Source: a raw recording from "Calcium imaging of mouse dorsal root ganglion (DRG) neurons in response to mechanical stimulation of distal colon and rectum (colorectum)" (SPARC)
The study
The authors image DRG neurons ex vivo, with the ganglia still connected to the colorectum, while applying mechanical and then chemical stimuli to the colorectum, to characterise colorectal afferents and map where they lie in thoracolumbar and lumbosacral DRG.

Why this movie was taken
It is one of many recordings across mice, ganglia and stimuli, not chosen for what it shows. It films the S1 DRG of a male mouse, 26.4 weeks, zymosan group (not explained in the record). VGLUT2 sensory neurons express GCaMP6f (brighter when calcium rises); only a small share of a ganglion's neurons serve the colon. The file name indicates mucosal shear (fluid flow along the colorectal lining); onset times are not recorded. Widefield; top panel, fluorescence as deposited, reduced in size; bottom panel, same field aligned, each spot's rise over its baseline relative to its surroundings (black none, white 4%), lightly smoothed. The bottom panel hides field-wide changes; focus shifts, movement or debris can light it up, and rings or crescents during shifts are probably dust. 175 frames, about 35 s (timed from other recordings), one in 12 kept, so brief events can be missed. Scale unknown.

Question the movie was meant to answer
Do any neurons in this ganglion change their calcium signal during mucosal shear, and if so, where and when?

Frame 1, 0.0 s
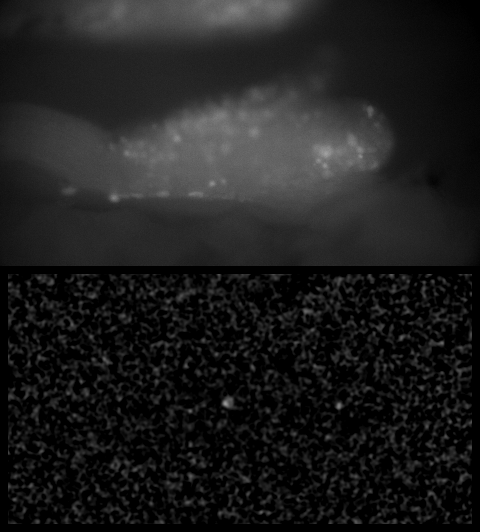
This is an S1 dorsal root ganglion still connected to the colorectum, so its sensory neurons can report what their distant endings feel. Each pseudounipolar soma sends one axon branch to the periphery and another toward the spinal cord. Force at a colorectal ending normally opens mechanosensitive channels, and if spikes result and reach the soma, voltage-gated calcium channels let calcium in and GCaMP6f brightens. Mucosal shear should favour afferents ending near the lining. In earlier recordings of this kind S1 held only about 8% of the lumbosacral colorectal afferents, and about a fifth of those were the mucosal class (PMC6513768), so I would expect one or a few scattered responders at most.

The VGLUT2 neurons are visible as bright somata crowded in the rounded end of the ganglion, along its upper flank and near the opposite, tapering end, where it continues into a paler nerve or root. That brightness reflects resting calcium, indicator level and focus, not firing.

The ganglion is mostly quiet, but a soma-sized spot mid-ganglion already sits about 2% above its surroundings. It is probably a neuron with elevated calcium, either spontaneously active or recovering from earlier firing. A second spot, at the edge of the rounded-end cluster, is narrower than a soma and may be noise. With stimulus onset unknown, neither can yet be attributed to shear.

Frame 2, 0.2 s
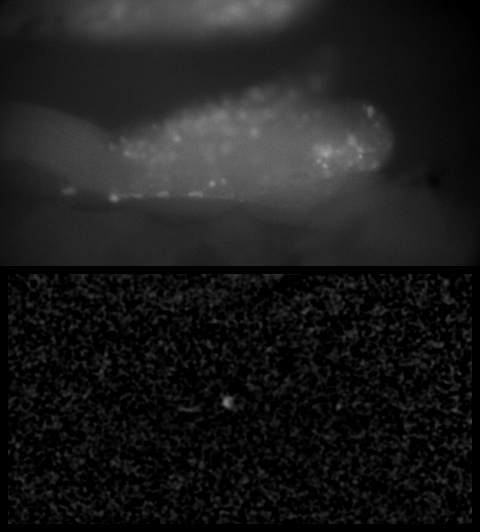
The mid-ganglion neuron is holding its calcium up while the rest of the ganglion stays quiet. Its compact spot remains in place and about as strong as before, while the background flicker around it has eased, which makes a random fluctuation less likely. A level that barely changes over 0.2 s fits either the slow tail of an earlier transient, as calcium is pumped out and unbinds from GCaMP6f, or continued firing that keeps topping it up. No bright soma stands out there in the raw image, so the cell is probably dim at rest or lies deeper.

The spot at the edge of the rounded-end cluster has nearly sunk into the background, from about 2% to 0.2% in 0.2 s. That is faster than a somatic GCaMP6f signal usually clears, so noise is the better reading. No new cell has clearly joined, so there is still no sign of a response to shear.

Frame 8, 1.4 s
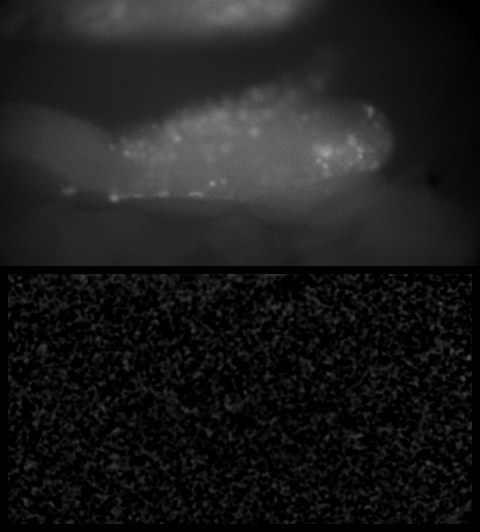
The mid-ganglion neuron clears its calcium, and with it the only clear rise in the ganglion fades to nearly the level of the background. Its signal holds near 2% until about 0.4 s, has lost more than half by 0.8 s and is almost gone by 1.4 s. That suggests firing that stopped shortly before or within this interval, after which calcium was pumped out and unbound from GCaMP6f; the short plateau is close to the noise, so I would not read much into it.

The fading spot hollows into a small crescent, as cytoplasmic GCaMP6f around a dimmer nucleus might. Dust lit by a shift is unlikely: the tissue is essentially still here, and the larger dust rings elsewhere over the ganglion do not light up with it. The same spot also brightens for a second or two early in a distension recording of this ganglion, before any movement there, which supports a neuron that fires on its own.

No soma elsewhere shows a sustained rise, and without a stimulus onset this decay cannot be tied to shear.

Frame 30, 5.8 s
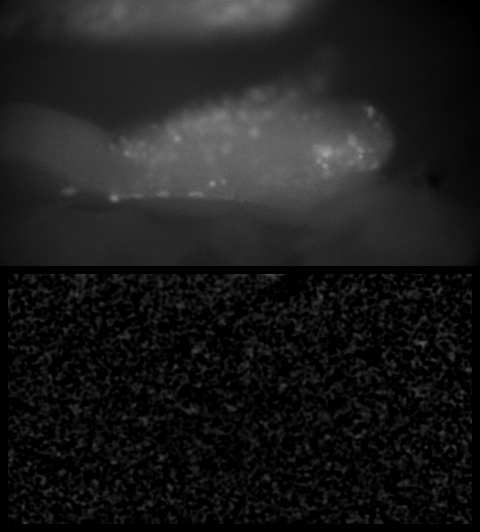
One neuron on the upper flank, toward the rounded end, may be starting to take up calcium. Its site brightens from about 4 s and is roughly 0.7% up by 5.8 s, while neighbouring parts of the flank stay flat and the ganglion is not moving. The signal is round and soma-sized but slow, and is seen in the fluorescence itself; the difference view hides it because the soma starts below its own baseline. A burst would rise faster, so low-rate firing or a slow calcium leak fits better. It is too weak to call yet.

A second change lies on the lower margin, toward the tapering end, where a spot rises from about 2 s to some 1% above its start, is clearest around 3.4 to 4.2 s and weakens by 4.8 s. It sits on the row of bright elongated bodies along the tissue edge, and a neighbouring part of that row lights with it, so a local edge movement competes with a neuron.

The other resting-bright somata keep their pattern and the mid-ganglion neuron does not fire again. The only other change, a faint brightening with a dark patch at the edge of the neighbouring out-of-focus tissue, lies outside the ganglion. None of these can be tied to shear without an onset time.

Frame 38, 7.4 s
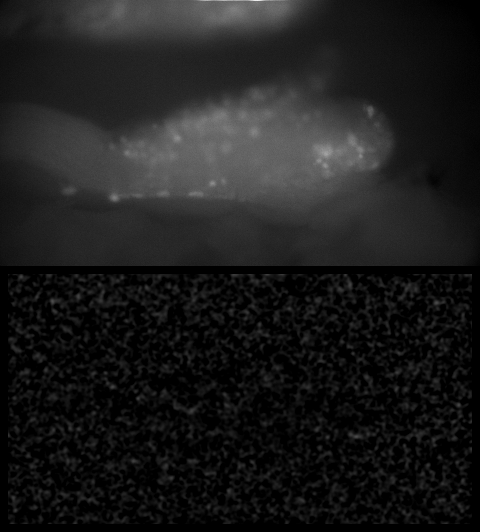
The upper-flank neuron keeps gaining calcium, from about 0.7% to about 1.5% above its starting level by 7.4 s. The rise stays confined to one soma-sized patch, blurred because this cell lies out of focus. No other soma in the rounded-end cluster, along the flank or near the tapering end rises with it, which argues against a general change in focus or illumination. A smooth climb over several seconds fits calcium building up under low-rate firing better than a single burst.

A faint crescent in the middle of the ganglion and a streak along the lower edge of the rounded-end cluster are not neurons. Both are lower rims of rings at sites that light up again, as larger discs, when the tissue moves further in another recording of this ganglion, as dust in the optics would. They do not count against the earlier mid-ganglion neuron, whose spot was smaller and filled.

They show that the preparation starts to move at about 6.6 s, when the stabilised image begins to be corrected and a bright strip grows along the image border. Fluid flow in the colorectum could tug on the tissue, but that is a guess, and the flank rise was already under way before it.

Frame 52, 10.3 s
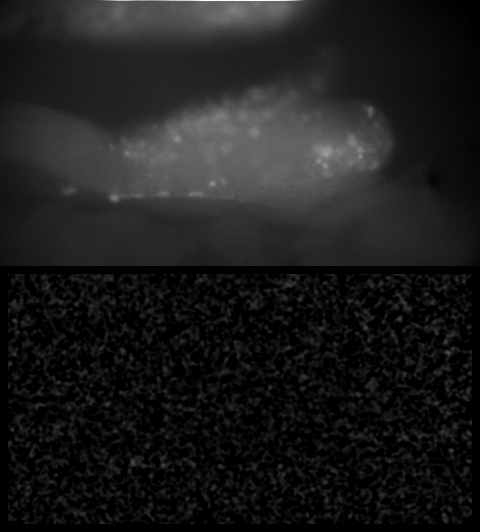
The upper-flank neuron holds its raised calcium, about 1.4 to 1.8% above its starting level, rather than falling back as after a burst. The lower-margin site toward the tapering end also rises again: it brightens from about 8 s, peaks near 8.9 s at roughly 1.5% above its start, and is mostly gone by 10.3 s. A rise within a second and a slower fade could reflect a short burst of spikes letting calcium into a soma, followed by its removal, and this is the second rise there.

Movement is at least as likely for the lower margin. The signal lies on the row of bright, elongated bodies along a sharp tissue edge, a weaker patch further along the row appears as it fades, and the ganglion is displaced most at about this time. The crescents mid-ganglion and below the rounded-end cluster, rims of the dust rings, strengthen with that displacement.

The flank signal is harder to explain this way: it is a single filled patch without a matching dark side, and it began before the movement. It is the better candidate for a neuron, though not yet one that can be tied to shear.

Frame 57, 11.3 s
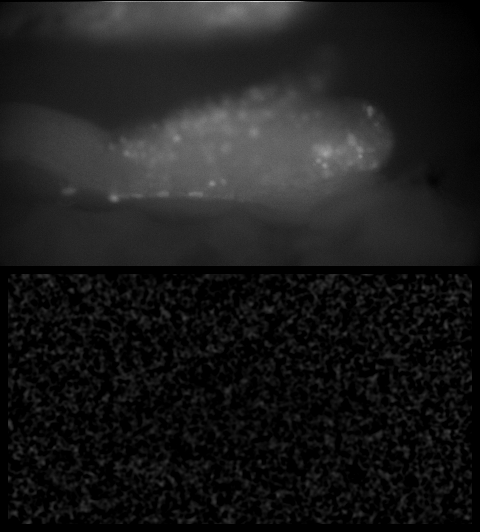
The upper-flank neuron stays about 1.8% above its starting level, while the other visible VGLUT2 neurons stay at resting calcium. A level held for seconds could reflect continued low-rate firing: in paired recordings from DRG neurons, spikes at about 8 per second merge into a raised GCaMP6f level instead of separate transients (PMC6513768). Slow calcium entry or release without spikes would look similar.

The last trace at the lower margin, toward the tapering end, sinks to near the background by about 10.5 s. That site has now risen twice, near 4 s and near 8.9 s. If it was a neuron, it fired two brief bursts and cleared its calcium within about two seconds each time.

The mid-ganglion crescent and the streak below the rounded-end cluster fade too, but the preparation has not settled: the displacement being corrected keeps growing to about 11 s and then begins to jump back and forth. The crescents depend on its direction and size, so their absence does not mean stillness.

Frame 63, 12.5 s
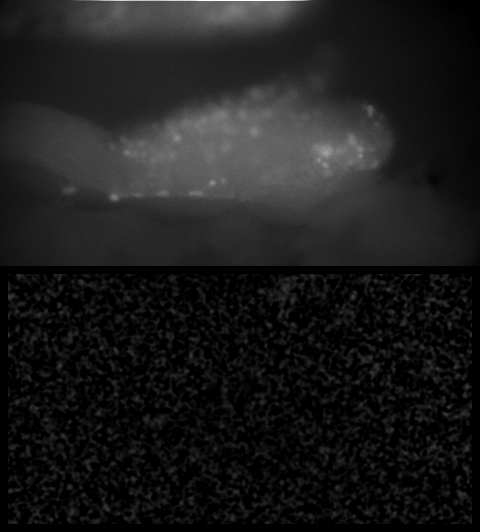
The upper-flank neuron remains about 1.8% above its starting level, so its calcium has now been high for several seconds without decaying. No soma in the rounded-end cluster, elsewhere along the flank or near the tapering end rises above the flicker. The lower-margin site is quiet, about two seconds after its second rise faded, which argues against sustained firing there.

The preparation is now jumping to and fro from view to view, and the faint, diffuse brightening from about 12.3 s at the edge of the neighbouring out-of-focus tissue belongs to that movement, not to calcium in a neuron. The barely visible mid-ganglion streak at 12.5 s lies too close to a dust rim to count.

The flank neuron's level does not jump along with the tissue, which favours calcium over movement. Whether shear is driving it remains open without an onset time.

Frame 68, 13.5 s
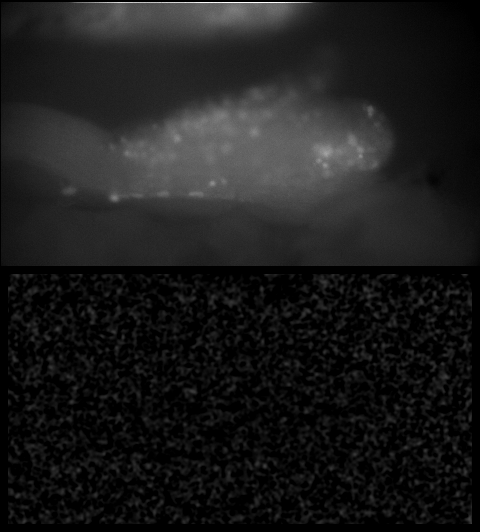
The upper-flank neuron holds its calcium at the same raised level for another second, near 1.8%, and the other VGLUT2 neurons stay at rest. The mid-ganglion neuron and the lower-margin site are quiet. Two faint specks near the upper edge of the rounded end at 13.3 s are gone by 13.5 s. A strong spike burst should leave calcium raised for longer, so they are most likely noise.

The diffuse brightening at the neighbouring tissue's edge comes and goes and is lost by 13.5 s, as expected of tissue that moves to and fro. The image borders shift while the ganglion stays in place, so the deposited movie was probably already stabilised, hiding small real tissue movements. Dust fixed in the optics would then slide relative to the ganglion, which explains the earlier crescents. The flank signal stays with the ganglion instead, as a cell should. Nothing yet fixes when shear began.

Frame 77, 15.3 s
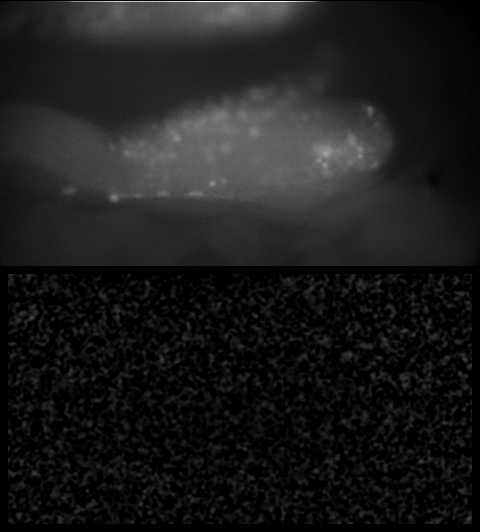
The upper-flank neuron stays raised by about 1.8% through these 1.8 s, neither growing nor decaying. No compact signal rises and holds in the rounded-end cluster, elsewhere along the flank or near the tapering end. The lower-margin site has been quiet for nearly five seconds, so if that was a neuron it fired in brief bursts and is not under sustained drive.

The image borders keep shifting while the ganglion holds its place, which supports my suggestion that the movie was stabilised. The dust rings now show faint upper rims where lower rims showed before, so the dust has slid the other way relative to the tissue. A steady signal that ignores this reversal is hard to blame on movement, which strengthens the flank neuron.

Its plateau could mean steady low-rate firing, as from a slowly adapting ending under flow, or a slow calcium change unrelated to the stimulus; this movie alone cannot separate these.

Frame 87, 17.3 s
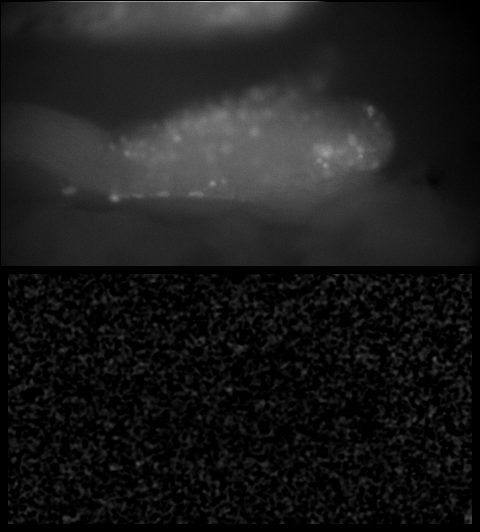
The upper-flank neuron keeps its calcium raised, drifting from about 1.8 to 2.1% by 17.3 s, while the other visible VGLUT2 neurons stay at rest and the brightly resting cells look the same in the raw image. Brief specks around 16.3 to 16.7 s, the brightest just outside the upper flank, do not persist, whereas calcium from a strong burst should take longer to clear. A faint brightening at the neighbouring tissue's edge also comes and goes with the tissue's movement.

The mid-ganglion neuron and the lower-margin site remain silent, the latter now for nearly seven seconds. If shear is already flowing, slowly adapting afferents would be expected to keep firing and hold calcium up, and only the flank cell behaves that way. The quiet elsewhere says less about rapidly adapting afferents, which may fire only a few spikes at onset, or about cells in other focal planes.

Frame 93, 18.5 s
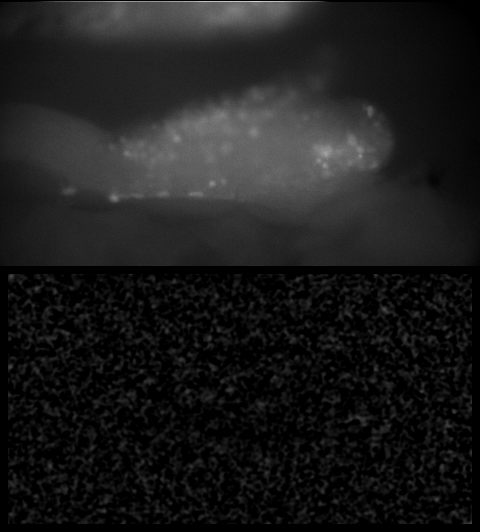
The upper-flank neuron remains the only cell with raised calcium, near 2% above its starting level, and it does not change visibly in this interval. From about 17.9 s a faint patch recurs in the rounded-end cluster, and by 18.5 s it has become a short streak with weaker ones beside it, but this is probably not calcium.

The streaks lie on one of the fixed dust rings, which covers the lower part of that cluster and shows its rim whenever the tissue is displaced; the same ring gave the streak seen at about 6.6 to 8.9 s. Calcium filling a firing soma should instead give a compact spot that stays with the cell. The neighbouring tissue's edge also brightened at 17.5 to 17.7 s, in keeping with continued movement. The cluster's neurons therefore give no sign of being driven.

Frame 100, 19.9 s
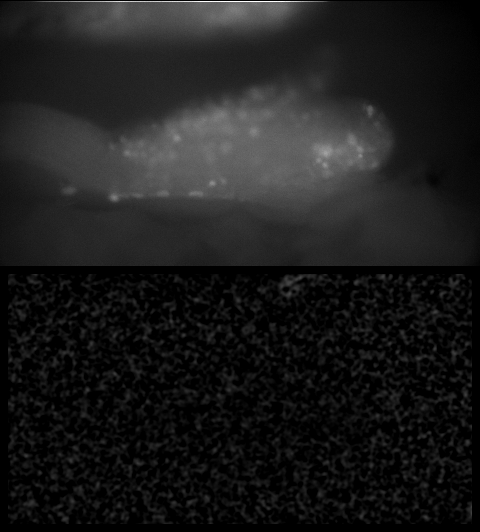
The upper-flank neuron holds its calcium near 2% above its starting level, and no other cell joins it. The streak among the rounded-end somata holds to about 18.7 s, weakens at 18.9 s, flickers faintly at the same place around 19.5 to 19.7 s and is lost by 19.9 s. It never rounds up into a spot, and its place and shape match the dust ring over that cluster, so it says nothing about those neurons.

A faint mid-ganglion trace at 19.5 to 19.7 s lies on another dust rim and is not renewed firing of the neuron seen at the start. At 19.9 s a small ring appears at the neighbouring tissue's edge, outside the ganglion, as that edge shifts. The contrast is useful: movement gives thin rims that flicker from view to view, while the flank neuron gives a filled patch that persists. No response can yet be timed against shear.

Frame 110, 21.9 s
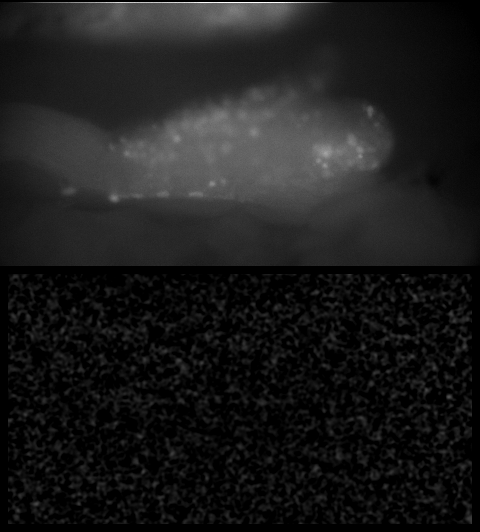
The upper-flank neuron stays raised by about 1.9% for another two seconds, and the rest of the visible VGLUT2 neurons stay at resting calcium. The rounded-end cluster shows nothing that holds. The lower-margin site, quiet since its second rise, edges up by about half a percent toward 21.9 s, too little to count as firing.

The clearest sudden changes lie outside the ganglion, in the neighbouring out-of-focus tissue. A dark patch with a faint halo appears there at 20.3 s, fades by 20.5 s and is gone by 20.9 s, when that tissue's edge briefly brightens. A local dimming that recovers within about half a second is probably slight tissue movement or passing debris, with the halo arising from comparison with the surroundings.

The flank neuron shows no step at these moments, so its calcium level is not simply following that tissue. There is still no onset time to link it to shear.

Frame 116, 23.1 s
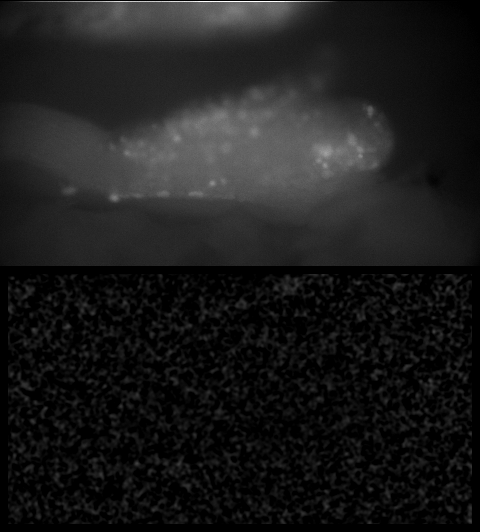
The upper-flank neuron stays about 1.8% above its starting level, and no other soma in the rounded-end cluster, along the flank or near the tapering end rises above the flicker. The lower-margin site is up by about half a percent around 22 to 23 s, a third and much weaker rise than the earlier two. It comes while the tissue is moving, so slight displacement of that sharp edge is the likelier cause.

Outside the ganglion, the edge of the neighbouring out-of-focus tissue brightens faintly at 22.3 s, darkens at 22.7 s and brightens again by 23.1 s. Calcium decay in a cell would not swing below baseline and back within half a second, so this is probably the tissue edge moving to and fro relative to the stabilised ganglion. What moves the tissue is unknown; bath or colorectal flow could, but this does not mark shear onset. The flank neuron's steady level through these reversals again favours calcium over movement.

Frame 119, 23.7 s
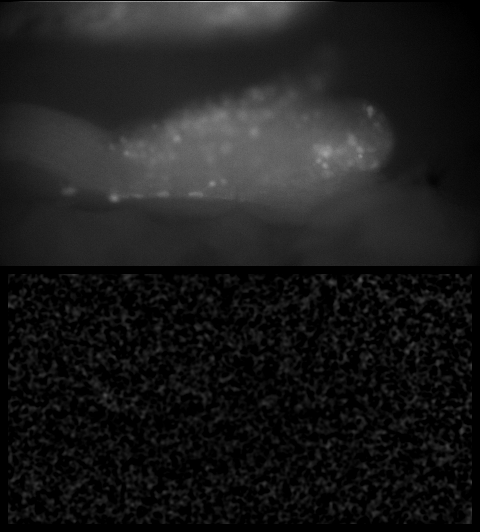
The upper-flank neuron keeps its calcium raised by about 1.9%, unchanged. A weak new trace appears near the tapering end, where the ganglion narrows into the paler nerve or root: it is barely above the flicker at 23.5 s, and by 23.7 s it is a faint speck on a short slanting streak.

A soma starting to take in calcium could begin this dimly, but the trace lies about where the upper edge of the nerve or root meets the ganglion and seems to run along that edge, with no distinct bright soma at the spot. A slight movement of that edge is therefore likelier. A compact spot that grows and then fades over a second or so would favour a neuron.

The brightening of the neighbouring tissue's edge is fading at 23.3 s and lost by 23.5 s, as expected if that tissue is still moving slightly. There is still no onset time that would link the flank neuron to shear.

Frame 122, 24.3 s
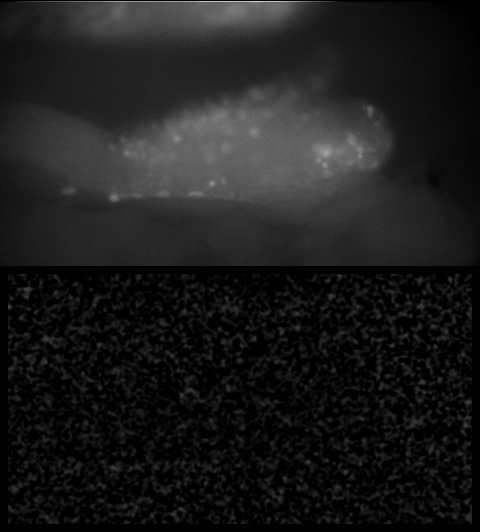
The weak trace near the tapering end does not grow into a neuronal signal. By 23.9 s it is a bare speck, and by 24.1 s it is lost in the flicker. Calcium from a strong burst should have built a compact spot and cleared more slowly, so slight movement of the nerve or root edge, or noise, remains the better explanation.

A faint arc appears at 24.1 s just inside the upper flank, between the tapering end and mid-ganglion, and stays in place at 24.3 s. It is the upper rim of one of the fixed dust rings rather than cytoplasm around a nucleus, since it has no bright centre and the whole disc lights up at the same place in another recording of this ganglion when the tissue shifts.

The upper-flank neuron toward the rounded end, a separate and filled patch, stays raised near 2%. The other VGLUT2 neurons stay at resting calcium, and nothing yet times the flank signal against shear.

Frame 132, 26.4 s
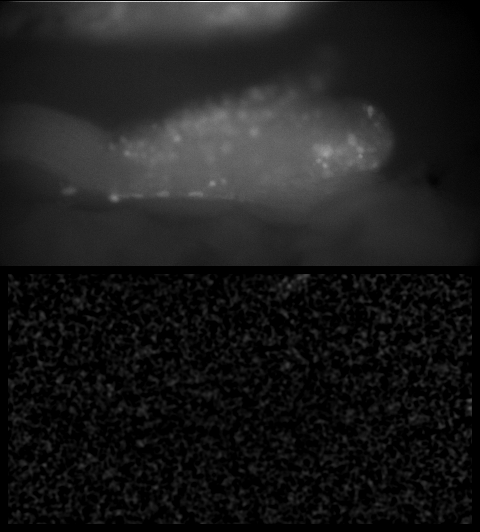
The upper-flank neuron gains a little more calcium, from about 1.9% to about 2.2% above its starting level by 26.4 s, after some fourteen seconds of near-steady level. The step is small, but it is carried by the same soma-sized patch, which suggests slightly faster firing or continued slow calcium entry. No other soma in the rounded-end cluster, along the flank or near the tapering end rises and holds.

The arc nearer the tapering end is lost by 24.7 s without filling in. A weak mid-ganglion trace at 25.3 s, gone by 25.7 s, lies on the upper rim of a dust ring, so neither marks a firing cell.

The edge of the neighbouring out-of-focus tissue brightens faintly at 24.7 s, 25.7 s and more clearly at 26.4 s, fading in between, as that tissue keeps moving. Some of the flank change could come from this movement, but other bright somata on the flank do not follow it. The lower-margin site shows nothing above its baseline.

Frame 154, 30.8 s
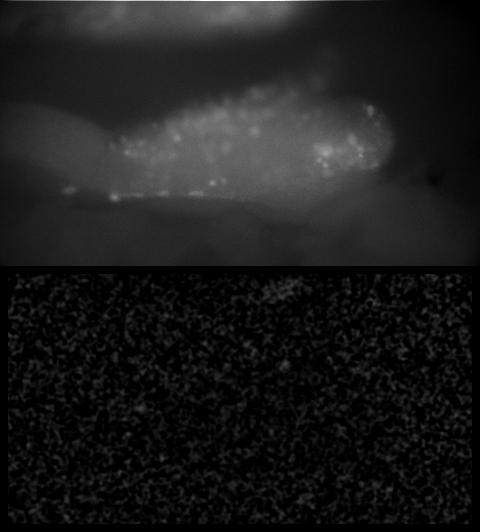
The upper-flank neuron, toward the rounded end, carries its calcium up to about 2.5% above its starting level and now shows as a small rounded spot by 30.8 s. It is the continuation of a rise that began around 4 s, so the cell has been gaining and holding calcium for most of the movie rather than just starting. There is no rapid transient as after a strong burst; sustained low-rate firing or slow calcium entry fits better.

The same site holds a sharply focused soma in another shear recording of this ganglion at a different focal plane, where it rises by about 4% from roughly 13 s. In a distension recording at that plane it shows no rise. That pattern suits a mucosal afferent, though two shear recordings without onset times cannot prove it.

The tissue stops jumping at about 28.7 s and rests slightly displaced, with the neighbouring tissue's edge bright from 27.2 s. The flank signal neither steps up nor drops then, which argues against movement as its cause.

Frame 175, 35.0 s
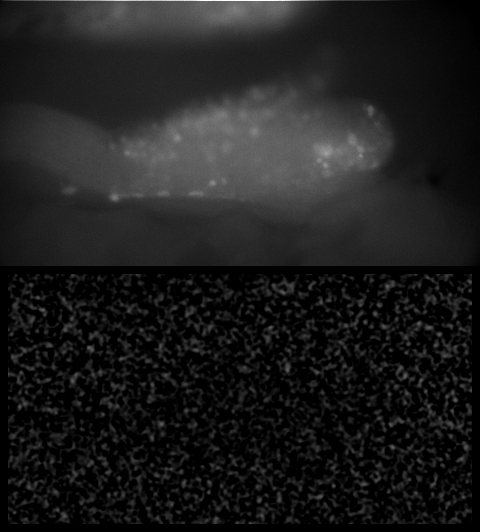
The upper-flank neuron ends the recording with its calcium still raised, about 2.5% above its starting level. It strengthens to about 3% near 32.6 s, dips to about 2% around 33.6 s and recovers by 34.2 s; at 35.0 s the signal is harder to see only because noise over the whole field is stronger. The brief peak and dip could be a few extra spikes, but the neighbouring tissue's edge dips at 33.6 s too, so slight movement may contribute to those fluctuations. It does not account for the slow rise beneath them, which began while the tissue was still.

Across the movie this is the one soma that gains calcium and keeps it. A slow climb of 2 to 3% falls short of the rule used for colorectal afferents in earlier work, a 3% rise within 200 ms (PMC6513768), but this cell is blurred, so its true change is probably larger. It is a likely but unproven shear-responsive neuron. The mid-ganglion neuron at the start probably fired on its own, and the lower-margin rises near 4 and 8.9 s remain unresolved. Brief or deep firing could still have been missed.

